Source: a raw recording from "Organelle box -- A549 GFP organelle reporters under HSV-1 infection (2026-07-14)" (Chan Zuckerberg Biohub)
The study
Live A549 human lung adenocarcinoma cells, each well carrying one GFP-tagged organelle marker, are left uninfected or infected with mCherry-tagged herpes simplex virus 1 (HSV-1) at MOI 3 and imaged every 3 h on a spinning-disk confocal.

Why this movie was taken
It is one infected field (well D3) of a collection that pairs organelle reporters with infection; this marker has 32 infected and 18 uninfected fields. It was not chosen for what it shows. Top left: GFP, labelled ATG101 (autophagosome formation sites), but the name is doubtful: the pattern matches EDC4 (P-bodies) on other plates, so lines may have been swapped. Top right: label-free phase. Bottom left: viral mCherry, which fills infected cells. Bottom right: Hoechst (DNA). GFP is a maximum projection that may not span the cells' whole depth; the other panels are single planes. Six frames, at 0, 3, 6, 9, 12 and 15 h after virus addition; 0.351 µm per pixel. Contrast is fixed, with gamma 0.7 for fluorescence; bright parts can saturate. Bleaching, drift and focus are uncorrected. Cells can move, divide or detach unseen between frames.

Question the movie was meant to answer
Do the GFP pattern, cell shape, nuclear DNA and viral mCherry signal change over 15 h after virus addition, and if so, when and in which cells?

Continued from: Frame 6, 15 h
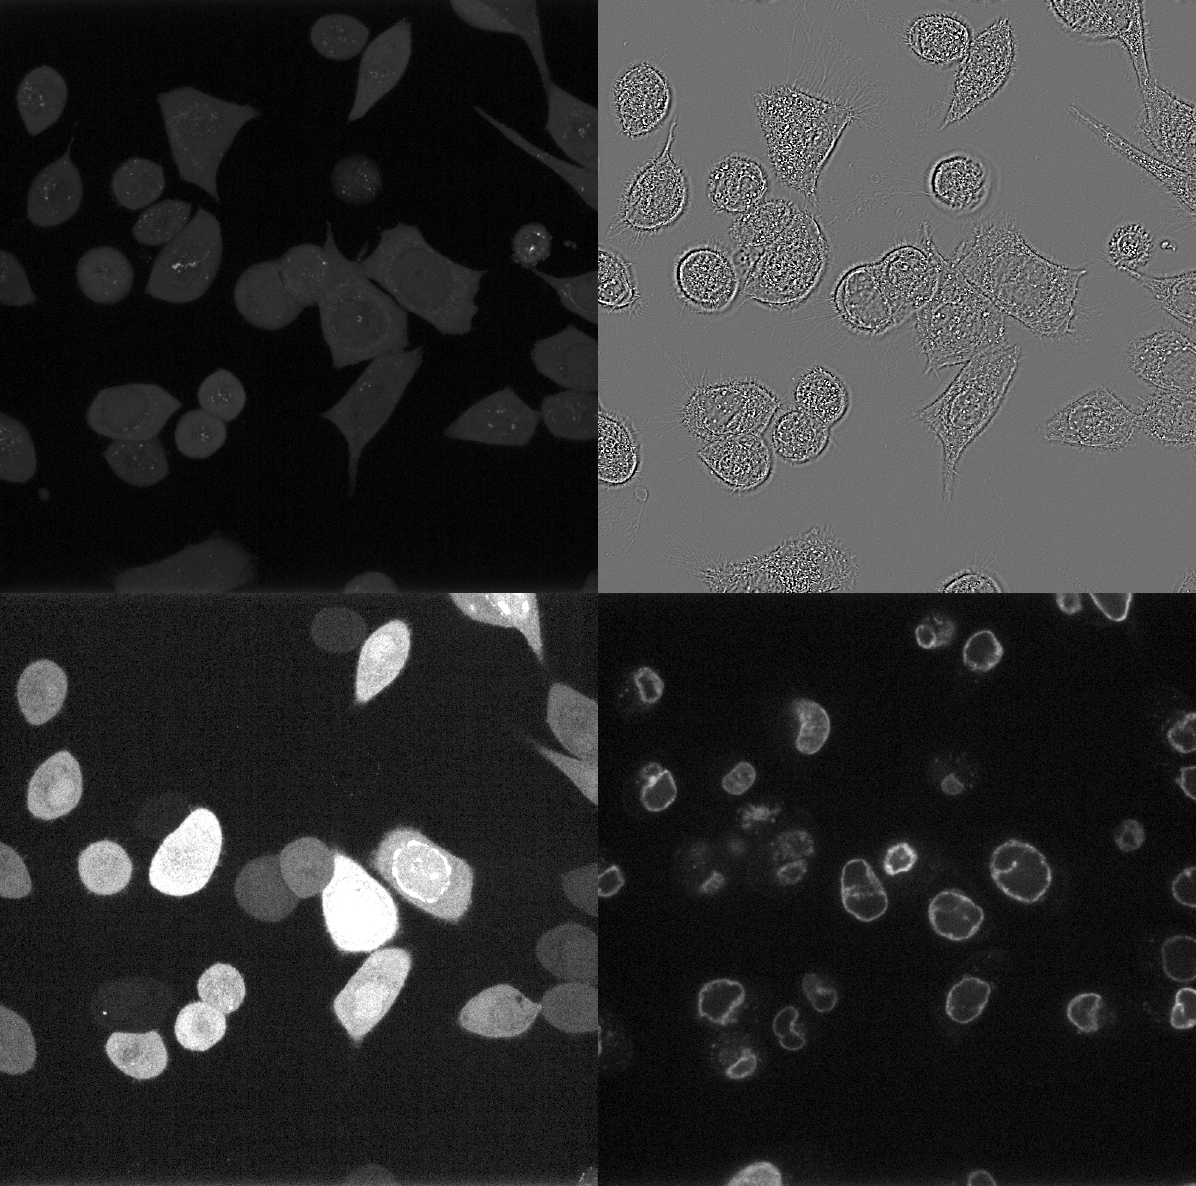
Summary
These A549 cells progress asynchronously through HSV-1 infection. At 0 h they are spread, with filled interphase nuclei, GFP puncta and no mCherry. By 3 h many retract or round, some nuclei have dimmer interiors, and three cells show a trace of reporter. Seven cells clearly express mCherry at 6 h. Several have Hoechst at the nuclear rim, probably because replication compartments displace host chromatin, as other work reports (PMC6832731, PMC5378911). By 9–15 h most cells are positive and the early ones are very bright. In the leading spread cell, mCherry forms discrete foci (6–9 h), fills the nucleus (12 h), then forms a broken peripheral band (15 h), suggesting staged movement of viral protein.

GFP puncta thin out and the diffuse GFP falls by about half. Curved streaks or fine threads form in several cells from 9 h, including one without mCherry.

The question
The movie answers much of it, especially beside uninfected fields. mCherry gain is clear from 6 to 15 h, in most cells. DNA remodelling is also clear: rim-lined nuclei accumulate from 6 h and none appeared in two uninfected fields, while the large upper cell and one at the bottom edge, both mCherry-negative, keep filled nuclei through 15 h. Shape changes from 3 h. The area covered by cells roughly halves by 15 h, as in two other infected fields, whereas in three uninfected fields cells spread, so retraction belongs to the infected wells. Yet mCherry-negative cells here round and retract too, so it does not mark which cells express the reporter; early infection or signals from neighbours could explain that.

GFP is mixed. The early drop in puncta also occurs in two of three uninfected fields, so it is not specific to infection. Diffuse GFP falls about 45–50% in three infected fields but changes far less or rises in the uninfected ones, so simple bleaching is unlikely to explain it; the two negative cells dim as well. Viral host shutoff is one possible cause, untested here. Streaks appear in another infected field and were not seen in three uninfected fields at the times examined. The marker's identity is still needed.

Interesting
1. Chromatin remodelling can precede strong reporter expression. The partner cell is filled at 9 h, hollow but faint at 12 h and clearly positive at 15 h, and the cell beside the small pair is hollow yet barely positive from 9 to 15 h. The reporter may depend on late expression, or that second infection may stall. Confidence is fairly high for the order, low for the cause. Test with ICP4 and ICP8 staining and a viral DNA replication inhibitor.

2. The leading cell's nuclear profile nearly doubles between 3 and 15 h, from about 210 to 410 µm², as its viral foci give way to a peripheral band, and its bright neighbour's also nearly doubles. Nuclear volume grows late in HSV-1-infected Vero cells in other work (PMC6832731). Compartment growth followed by capsid assembly or egress could explain this. Confidence is moderate for enlargement, as flattening could mimic it in a single plane, and low for mechanism. Test with z-stacks, faster imaging, and capsid and lamin labels.

3. GFP shifts from puncta to threads: in the spindle cell at 9 h, fading by 12 h; in the partner cell at 12 h; in the teardrop-shaped and an edge cell at 15 h. The marker may gather transiently along membranes or cytoskeleton. Confidence is moderate that this accompanies infection, low for what the threads are. Test with EDC4, ATG101, tubulin and Golgi co-staining and a vhs-null virus.

